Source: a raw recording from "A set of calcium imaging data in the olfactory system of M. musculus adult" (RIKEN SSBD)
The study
The authors use in vivo two-photon GCaMP imaging at several levels of the adult mouse olfactory system to compare activity during nasal airflow (natural breathing, artificial sniffing or continuous flow) and during odors at several dilutions.

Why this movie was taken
It is one of a series of odor trials. A living, tracheotomized mouse receives artificial sniffing (one cycle per 0.6 s, inferred) and acetophenone (1:100, inferred from the file name). GCaMP3, brighter when calcium rises, is in mitral/tufted cells of the olfactory bulb; the signal is inferred to be from their dendrites in glomeruli. Both panels show the same 509 x 509 µm field. Left: fluorescence, gray. Right: dF/F against the mean of 48-53 s; black no change, red to yellow to white increase, blue to cyan decrease. 88 frames, 0.429 s apart (3-frame running mean), cover 39.9-77.3 s of an 81 s recording. Stimulus times are not recorded; odor onset at about 55 s is inferred from other trials, and its end is unknown. No motion or bleaching correction. Single sniffs cannot be resolved; fast flicker or banding may be aliasing.

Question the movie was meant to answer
Does mitral/tufted cell calcium change around the time of the odor, where in the field, in which direction, and for how long?

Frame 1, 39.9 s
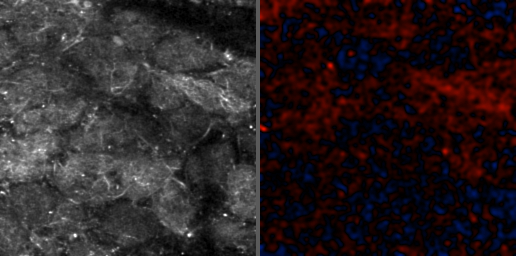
The mitral and tufted cells of this mouse's olfactory bulb are at low, uneven baseline activity, about 15 s before the inferred odor onset. Their GCaMP3-filled dendrites probably form the rounded, hazy territories packed across the field, each the size of a glomerulus and threaded by bright fine processes; the dark gaps between them are likely periglomerular cell bodies, which lack the sensor, and the broad dark band at one edge is probably a blood vessel.

In each glomerulus, axons of sensory neurons sharing one odorant receptor release glutamate onto these dendritic tufts, and local interneurons inhibit them. Calcium therefore reports the balance of excitation and inhibition in one receptor channel. Because sensory neurons can also respond to airflow itself, artificial sniffing may already drive some channels. The experiment asks what acetophenone adds to, or subtracts from, that activity.

For now, dF/F is weakly positive over a neighbourhood of glomeruli, most clearly in the elongated one with dense, bright dendrites, and mottled around zero elsewhere. Since the reference is the later 48–53 s mean, this means slightly more calcium now than then, not an odor response. Sniff-driven activity sampled at a particular phase, slow drift, bleaching or slight tissue movement could each produce it.

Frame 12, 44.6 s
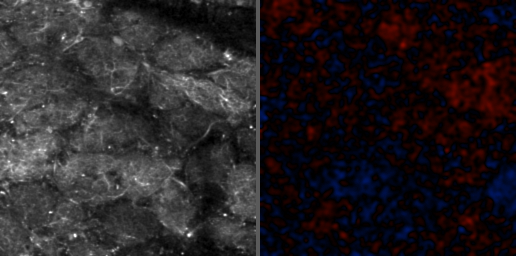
The mitral and tufted cells are still at baseline, but their calcium is not steady. It wavers weakly, and glomeruli do so separately. A glomerulus lying against the vessel, next to one with bright looping dendrites, brightens by about 12% around 40.8 s, just as the signal in the elongated one fades. The elongated glomerulus and its neighbour then recover, dim again by 43.8 s and are weakly positive now. The bright glomerulus cut off by the field edge, beyond the elongated one, has slipped from about 7% above its reference to about 5% below it, and the wide one with curved dendrites is also slightly below.

This waxing and waning argues against bleaching or slow drift as the sole cause, since those should not reverse. Some patches fit glomerular outlines, so they probably reflect shared input to each group of dendrites, either spontaneous or airflow-driven, with local inhibition shaping it. Aliased sniff rhythm and small tissue shifts remain possible. Nothing here is a sustained response; these fluctuations set the level an odor response must exceed.

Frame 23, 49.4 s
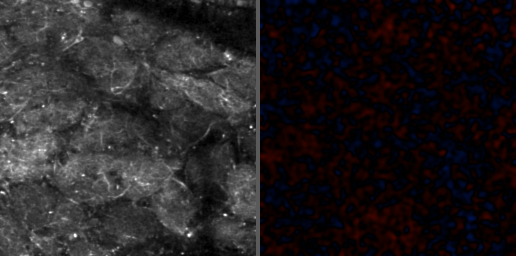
The mitral and tufted cells are still at pre-odor baseline, and their glomeruli keep fluctuating independently. Calcium in the elongated glomerulus falls from above its reference at 44.6 s to below it by 46.3–46.8 s, then returns by 47.6 s. Its neighbour toward the edge is still positive at 45.9 s as this dip begins. A faintly labelled glomerulus lying inside the dark gap stays low longer, about 4–6% down from 45.9 to 48.1 s, while the bright edge-cut glomerulus next to it moves from below its reference to slightly above it at 48.1–48.5 s.

The elongated dip fills that glomerulus and stops near its border, which fits a shared change in one channel's dendrites better than tissue movement. Briefly weaker sensory drive or stronger local inhibition could cause it, although aliased sniffing could still contribute to the shorter swings. The near-flat map at 49.4 s does not show that activity has stopped, because this moment lies inside the 48–53 s reference. No odor-like response is present.

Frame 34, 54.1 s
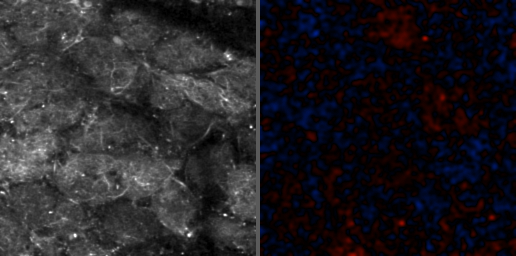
The mitral and tufted cells remain at pre-odor baseline, with brief, weak swings rather than a sustained response. The clearest is in the faint glomerulus inside the dark gap: a patch at its upper part is positive at 50.2 s, most of its territory follows at 51.1 s, at about 6%, and the rise is gone by 51.9 s. A short burst of shared sensory or airflow-driven input to these dendrites could produce this, and it shows that the gap holds labelled, active dendrites.

At 51.1 s, however, a weak rise also crosses the far-edge glomerulus and the wide one, and nearly the same strip is below reference at 53.2 s. A strip crossing several receptor channels along the scan direction suggests aliased sniffing or slight tissue movement, and weakens a purely channel-specific reading.

By 54.1 s the glomerulus against the vessel, next to the looping one, is faintly positive, as are patches in and below the small one next to the elongated glomerulus. This precedes the inferred odor onset and is no stronger than earlier swings, so it cannot yet be called a response.

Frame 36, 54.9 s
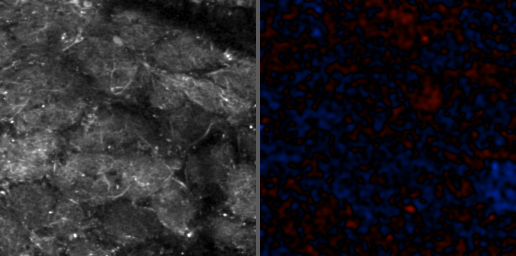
Mitral and tufted cells in one channel lose calcium just as the inferred odor onset approaches. Dendrites of the bright glomerulus cut off by the field edge, beside the dark gap, are only faintly and patchily below reference at 54.5 s. By 54.9 s the decrease, about 6%, spans most of their visible territory. Weaker sensory drive or stronger inhibition from periglomerular and short-axon cells could cause this. A thin positive strip along its upper border, however, leaves room for tissue movement or aliased sniffing.

The small glomerulus beside the elongated one stays weakly positive, and by 54.9 s the increase is concentrated within its outline while the patches below it have faded. That favours a shared change in its dendrites. The glomerulus against the vessel, next to the looping one, also remains faintly positive, but is weakening.

These changes are as small as earlier swings. The new dip could be the first odor effect, since timing is inferred and averaging blurs onset, but only persistence would show that.

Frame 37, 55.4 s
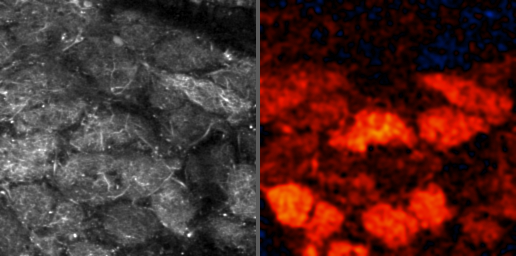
Mitral and tufted cells in a subset of receptor channels are now strongly excited, almost certainly by acetophenone. Within one displayed interval, GCaMP3 signal rises together, by 25–45%, in about eight glomeruli: the elongated one, the dim one below it, the central one, and a row of rounded ones farther from the vessel. The increases fill whole glomeruli and stop at their borders, far exceeding the earlier swings, so tissue movement is unlikely. Sensory axons probably release glutamate onto these tufts, with external tufted cells amplifying it.

The response is selective. The wide glomerulus with curved dendrites and the bright one at the far edge rise only weakly, and the faint one in the dark gap hardly changes. The large glomerulus between the vessel and the elongated one is about 3% below reference, no more than a baseline swing, so inhibition there is not shown. Weak signal between active glomeruli could be smaller responses or out-of-focus dendrites.

The edge-cut glomerulus's dip at 54.9 s has reversed, so it was probably another baseline fluctuation. Frame averaging blurs the exact onset.

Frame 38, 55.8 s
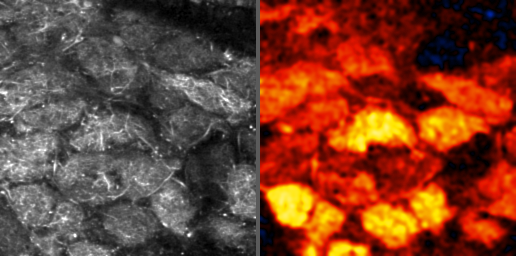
Acetophenone now recruits further receptor channels while the first group shows the full size of its response. Mitral and tufted dendrites that rose at 55.4 s about double their dF/F, most in the central glomerulus, the dim one below the elongated one, and the rounded row. Most of this gain is what three-frame averaging makes of one abrupt jump, so it need not mean that drive is still building. The elongated glomerulus gains less, perhaps partly because its high resting fluorescence dilutes the change.

A second group follows. The glomerulus with bright looping dendrites, between the central one and the vessel, was near reference and now rises by about a third across most of its territory; the edge-cut glomerulus and several opposite it climb too. Averaging affects all channels alike, so the looping glomerulus's lag of about 0.4 s behind the central one suggests genuinely later drive, probably from less sensitive receptors or a subsequent sniff. Glutamate input to these dendrites does vary in onset latency between glomeruli [PMC8059884].

Selectivity persists: the wide glomerulus rises weakly and unevenly, and the large one between the vessel and the elongated one stays at its reference.

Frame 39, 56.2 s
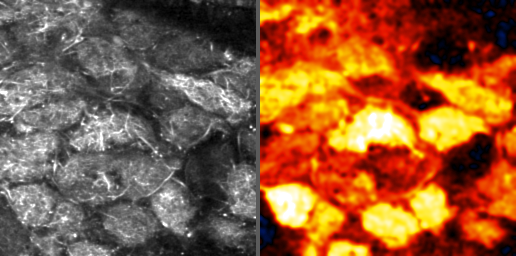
The late-recruited mitral and tufted dendrites are now catching up, while the early responders complete their jump. The looping glomerulus nearly doubles to about 62%, and the group farther along from it, opposite the edge-cut glomerulus, and the elongated one also climb clearly. The central glomerulus and the rounded one nearest the far edge reach the highest dF/F, near 135%, and the two larger members of the row opposite them reach 95–110%. Averaging alone would stretch one abrupt onset this far, so a build-up over successive sniffs is not required. Only the small glomerulus beside the strongest rounded one falls behind, adding little, so its drive may already be weakening or inhibition catching up.

Contrast between channels sharpens. The wide glomerulus stays weak and uneven despite strongly active neighbours, the edge-cut one gains only modestly, and the large one beside the vessel remains near reference. The small glomerulus beside the elongated one is weakly positive overall, at about 12%. The faint glomerulus in the dark gap stays near reference as a whole but shows patches below it; lateral inhibition could cause them, but they are small and lie in dim tissue, where noise or blood-flow changes could mimic it.

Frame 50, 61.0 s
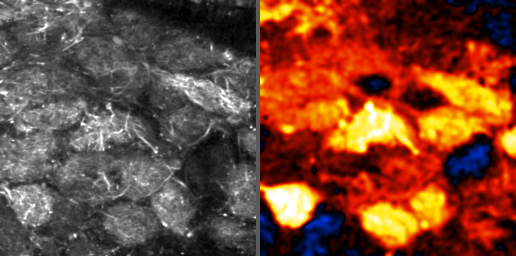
Acetophenone's response is now diverging between channels: some mitral and tufted populations stay excited while others adapt or become suppressed. Most early responders peak near 57.1 s and then decline at different rates. By 61.0 s the strongest rounded glomerulus keeps over 90% of its signal, the elongated, central and larger rounded ones about three quarters, and the dim one and the smaller rounded one about 60%. The small glomerulus beside the strongest rounded one loses its excitation by 58.8 s and falls about 10% below reference by 61.0 s, visibly dimming in raw fluorescence too. Another small one at the field edge beyond the row runs the same course later, from nearly 100% to baseline. The looping group fades to weak activity, and a glomerulus at the field edge below the elongated one builds late, peaks near 129% and stays high.

Since strong neighbours persist, odor withdrawal is an unlikely cause. Sensory adaptation, interneuron feedback or lateral inhibition could end the transient responses. Falling below baseline could mean inhibition, but loss of resting sensory drive would do the same: in other bulbs, suppressed mitral/tufted glomeruli nearly always lost glutamate input too [PMC8059884].

The faint glomerulus in the dark gap is now uniformly and persistently about 9% below reference. Its labelled dendrites wavered at baseline, so genuine suppression of this channel is likely, though blood-flow changes remain possible.

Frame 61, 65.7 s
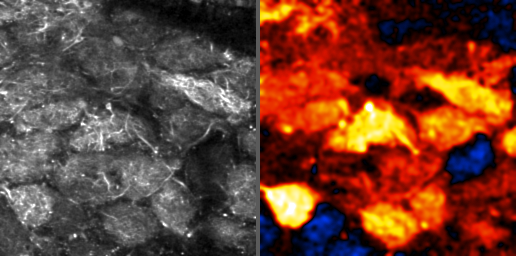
Acetophenone still holds the map in its divergent pattern, now with slow adaptation rather than new recruitment. Mitral and tufted dendrites lose calcium gradually and unequally: the late-recruited glomerulus at the field edge, the dim one below the elongated one and the smaller of the two rounded neighbours fade most clearly, the central one loses some of its peak, and the elongated one and the strongest rounded one stay high. Sensory adaptation and interneuron feedback could set different decline rates; bleaching may add a small shared drift. There is no abrupt, field-wide fall that would mark odor offset.

Suppression persists and spreads. The faint glomerulus in the dark gap and the small one beside the strongest rounded one stay about 11% below reference, and the small one at the field edge beyond the row has joined them. The glomerulus against the vessel, next to the looping one, was excited early but slips just below reference from about 62.5 s. It holds labelled dendrites, so adaptation or inhibition is plausible there, though vessel dilation could contribute. By contrast, a small patch inside the looping glomerulus's outline, on the side toward the central one, drifts back to baseline by 65.7 s.

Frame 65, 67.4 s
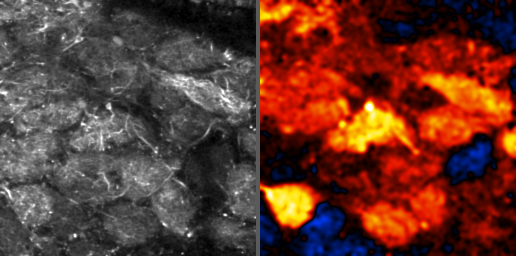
The excitatory drive from acetophenone is probably being withdrawn. Mitral and tufted calcium changes little until 67.0 s, then falls within one displayed interval in nearly every active channel: the elongated glomerulus, the dim one below it, the central one, the strongest rounded one and its two larger neighbours in the row. This synchrony differs from the earlier unequal adaptation and is too abrupt for bleaching. The likeliest cause is odor offset, with less glutamate from sensory axons. A single weaker or differently sampled sniff remains possible until the fall proves lasting, and averaging and GCaMP3 kinetics would blur a true offset.

Suppressed channels have not recovered in step. The faint glomerulus in the dark gap and the small one beside the strongest rounded one stay 10–14% below reference, and the far-edge glomerulus now shows weakly negative patches. By contrast, the large glomerulus beside the vessel, weakly excited during the later odor period, becomes more positive, and the late-recruited one at the field edge stops fading and edges up. Loss of lateral inhibition could do this, although both rises are still modest.

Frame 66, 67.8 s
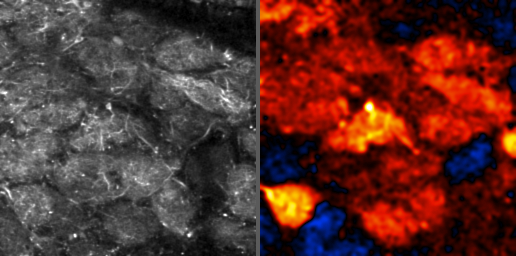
Acetophenone-evoked excitation keeps falling, which strengthens the odor-offset reading over a single weak sniff. Mitral and tufted dendrites lose more calcium in the elongated, central, dim and rounded-row glomeruli. The remaining signal probably reflects calcium clearance, GCaMP3 decay and lingering odor. A compact bright spot at the central glomerulus's border, about 12 by 16 µm and so probably an external tufted cell body, stays high while the tuft below it fades; larger cell bodies often clear calcium more slowly.

Other channels move the opposite way. The large glomerulus beside the vessel, held near 14% above reference through the later odor period, now rises to about 30% across its whole outline, beside the falling elongated one. This opposite change argues against a shared optical drift. Release of lateral inhibition that had capped its activity, or a true off-response, could produce it. The small glomerulus beside the elongated one also gains.

Release is not general: the far-edge glomerulus starts to drop below reference over part of its territory, while the faint glomerulus in the dark gap and the small one beside the strongest rounded one remain suppressed.

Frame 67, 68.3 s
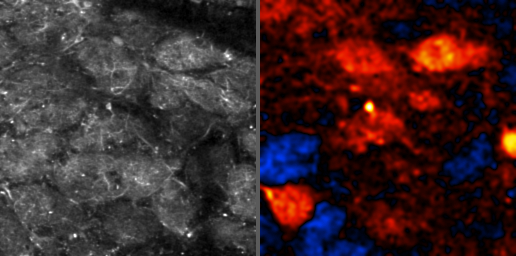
Mitral and tufted excitation has now largely collapsed, making acetophenone withdrawal the best explanation. The elongated and dim glomeruli and two of the rounded row reach near baseline, only about 1.3 s after the fall began, while the central and strongest rounded ones retain weaker signal. The probable tufted cell body at the central border stays bright, so decay is not uniform; slower calcium clearance could explain it.

Loss of odor drive exposes opposing responses. The large glomerulus beside the vessel gains more calcium, reaching about 40%. The small one beside the elongated one rises within its outline, and the looping one climbs from 16% to 27% as its surroundings darken. The late-recruited glomerulus at the field edge, which had been fading, also gains, so it is doing more than decaying slowly. Release from lateral inhibition or a receptor-specific off-response could do this. The far-edge glomerulus instead falls uniformly below reference, stopping at its borders, which suggests post-odor inhibition or reduced airflow-driven input. The faint glomerulus in the dark gap and the small suppressed one remain low, so their suppression outlasts most of the excitation.

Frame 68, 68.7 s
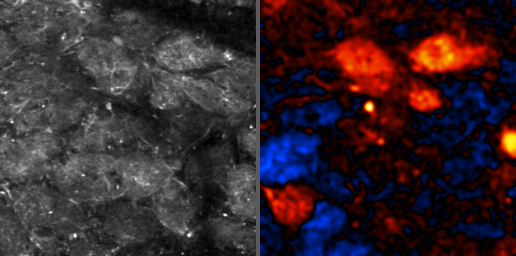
Acetophenone's excitation now gives way to a post-odor pattern: some channels rise while others undershoot baseline. Mitral and tufted dendrites in the small glomerulus beside the elongated one and in the looping glomerulus gain calcium within their outlines, and the late-recruited one at the field edge gains a little more. Slow decay cannot explain these rises, so release from inhibition, or a receptor-specific off-response, is more likely. In the looping channel the rise also fills the patch that had been held at or below reference during the odor, which fits suppression lifting there. The large glomerulus beside the vessel stays high but gains little more.

The elongated and dim glomeruli slip weakly below reference, as does tissue between the central and far-edge glomeruli. Lingering inhibition, adapted sensory input or afterhyperpolarization could cause this; bleaching or sniff aliasing could also contribute to such shallow decreases. The central tuft loses most of its remaining signal, while its probable tufted cell body stays bright, and the strongest rounded glomerulus declines more slowly. The far-edge glomerulus and the small suppressed one remain low.

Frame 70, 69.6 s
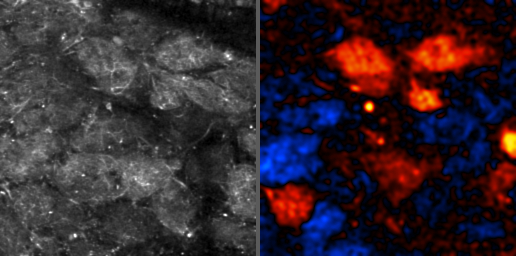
Acetophenone's aftermath is now a sequence of receptor-channel responses with their own timing, not a single decay. Mitral and tufted dendrites beside the vessel are losing calcium from their rebound, while the small glomerulus beside the elongated one keeps gaining and the looping one holds or rises slightly. Release from inhibition at different rates, or receptor-specific off-responses, could stagger them this way.

A new, weaker rise appears at 69.1 s and persists at 69.6 s in the bright-dendrite territory at the dark-gap end of the wide glomerulus; the edge-cut glomerulus also climbs. Both may be regaining airflow-driven input as inhibition lifts, but they are small enough for aliased sniffing to contribute.

The strongest rounded glomerulus now holds nearly steady, so its remaining signal looks less like simple decay and more like continuing drive. The far-edge and small suppressed glomeruli stay low, and the shallow undershoot between the central and far-edge glomeruli deepens, consistent with lingering inhibition or reduced sensory drive.

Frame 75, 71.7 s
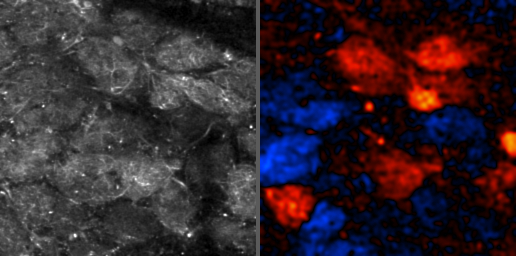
Mitral and tufted cells are settling from their post-odor responses at channel-specific rates. The looping glomerulus loses calcium until about 71.3 s and the one beside the vessel declines more slowly, whereas the small one beside the elongated glomerulus stays high near 44%, so these rises do not share one time course. The probable tufted cell body at the central border fades progressively, supporting slow calcium clearance rather than lasting drive.

Neighbouring channels also separate. Elongated-glomerulus dendrites move from shallow undershoot to weakly positive by 70.4 s, while the dim glomerulus below sinks more uniformly below reference. Recovered airflow input in one and lingering inhibition or reduced sensory drive in the other could explain this; bleaching alone could not. The wide glomerulus's bright-dendrite territory strengthens until about 70.9 s, then levels off.

Suppression is lifting unevenly: the faint glomerulus in the dark gap returns close to reference, but the far-edge and small suppressed glomeruli remain low. The strongest rounded one holds its excitation, favouring continued drive there.

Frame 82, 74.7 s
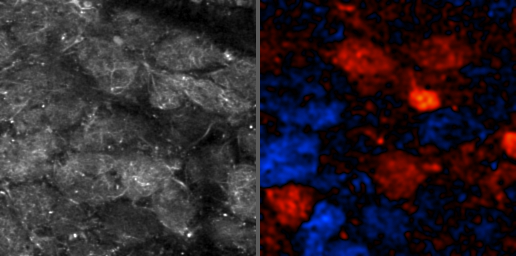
The post-odor rises are ending channel by channel. Mitral and tufted dendrites beside the vessel hold their calcium until about 72.6 s, lose much of it by 73.4 s and then drift toward baseline. The small glomerulus beside the elongated one falls over the same seconds, from about 44% to 30% by 73.8 s, but then regains some, while looping-glomerulus dendrites fade only slightly. A loss shared by some channels and not others points to weaker drive or returning inhibition there, not shared bleaching, though airflow sampling could sharpen the step.

Leftover excitation also runs down. The probable tufted cell body at the central border is almost back to baseline, completing the slow clearance. The late-recruited glomerulus at the field edge dims, and the strongest rounded one declines slowly, so any continuing drive there is weakening.

Recovery is uneven. The faint glomerulus in the dark gap rises about 7% above its reference, whereas the far-edge and small suppressed glomeruli remain clearly low and the dim one recovers only slightly. The larger member of the rounded row, strongly excited during the odor, is now about 6% below reference; late inhibition, reduced airflow input or bleaching could explain this.

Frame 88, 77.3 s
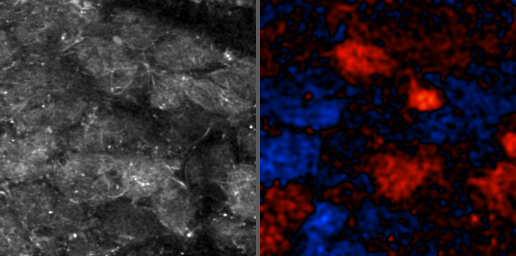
Mitral and tufted cells still have not returned to their pre-odor calcium pattern about 10 s after the probable odor offset, so acetophenone's aftermath outlasts this movie. The rise beside the vessel dissolves into weak, diffuse signal by about 76.0 s. Looping-glomerulus dendrites instead stop fading and regain a little calcium by 76.9 s, while the small glomerulus beside the elongated one dips to about 25% at 76.0 s and partly recovers. Persistent channel-specific airflow drive or altered inhibition could keep these apart.

Edge-cut dendrites rise across most of their territory at 76.9 s, whereas the elongated glomerulus dips weakly, eases, then falls below reference again at 77.3 s. Both changes are within the size of pre-odor swings, so fluctuating spontaneous or sniff-driven input may be re-emerging.

The strongest rounded glomerulus weakens and becomes mottled, consistent with its residual drive running down, while the territory in the field corner beside it climbs to about 14% above reference. The far-edge glomerulus stays low and the small suppressed one recovers slightly; bleaching may contribute, but cannot explain neighbouring increases.

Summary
Each glomerulus collects axons from sensory neurons sharing one odorant receptor. The GCaMP3 signal in its mitral and tufted dendrites therefore reports that channel's excitation, shaped by local inhibition.

From 39.9 to 54.9 s, calcium only wavered weakly, with some changes confined to single glomeruli and others perhaps due to aliased sniffing. At 55.4 s about eight glomeruli rose together, almost certainly driven by acetophenone; more, such as the looping one, joined about 0.4 s later. Most peaked near 57.1 s and then diverged. The strongest rounded glomerulus kept over 90% of its signal at 61.0 s, the central and elongated ones about three quarters, and the looping one faded. The small glomerulus beside the strongest rounded one turned from excitation to suppression by 60–61 s, followed by another at the field edge and, weakly, one against the vessel. A faintly labelled glomerulus inside the dark gap fell about 10% below reference.

After 67.0 s excitation fell abruptly across most active channels, probably because the odor ended. By 68.7 s four glomeruli had gained calcium: those beside the vessel, beside the elongated one, with looping dendrites, and the late-recruited one at the field edge. The far-edge glomerulus undershot. Several of these changes persisted at 77.3 s.

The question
The movie answers this clearly for where, which direction and how long calcium changes, but only partly for cause. Excitation begins around 55.4 s, with averaging blurring onset by about 0.4 s. It fills the elongated, dim, central and rounded-row glomeruli and others, and lasts about 12 s until the fall after 67.0 s. The 65.7 s frame shows strong increases beside confined decreases in the dark-gap glomerulus and small suppressed glomerulus. The 68.7 s frame shows post-odor rises and far-edge undershoot, which partly remain at 77.3 s, about 10 s after the fall. Two further trials of the same odor in this field repeat the onset, map, suppression, fall and post-odor rises almost exactly (map correlation 0.99 at 61 s), whereas the pre-odor swings do not repeat in step. The response is therefore locked to the trial. Without recorded stimulus times or an odor-free trial, attribution to acetophenone and its offset remains inferred, and the last shallow decreases may include bleaching.

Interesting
1. Four glomeruli gain calcium as excitation elsewhere collapses (67.4–69.6 s), and do so in all three trials. As whole glomeruli they were at or above reference beforehand, so this is not simply rebound from suppression. It could be release from lateral inhibition that had capped their activity, or a receptor-specific off-response. The rises are convincing; the mechanism is not. Imaging sensory axon calcium or glutamate in the same glomeruli, with and without GABA receptor block, would separate these.

2. The small glomerulus beside the strongest rounded one is excited, then suppressed by 60–61 s, and is still low at 77.3 s, again in all three trials. Delayed interneuron inhibition could overtake its sensory drive, but lost glutamate input is at least as likely: in other mouse bulbs, suppressed mitral/tufted glomeruli nearly always showed suppressed glutamate too [PMC8059884]. I am confident of the sign change and uncertain of its cause; blood-flow changes may contribute. Glutamate imaging beside a calcium-insensitive label, with periglomerular or short-axon cells silenced, would test this.

3. A compact spot at the central glomerulus's border, about 12 by 16 µm and probably an external tufted cell body, outlasts its tuft by several seconds; it halves about 3.4 s after the fall begins, its tuft in about 1.2 s. Slow somatic calcium clearance is likely, continued firing possible. Its identity is uncertain; a z-stack and targeted voltage recording would test both.

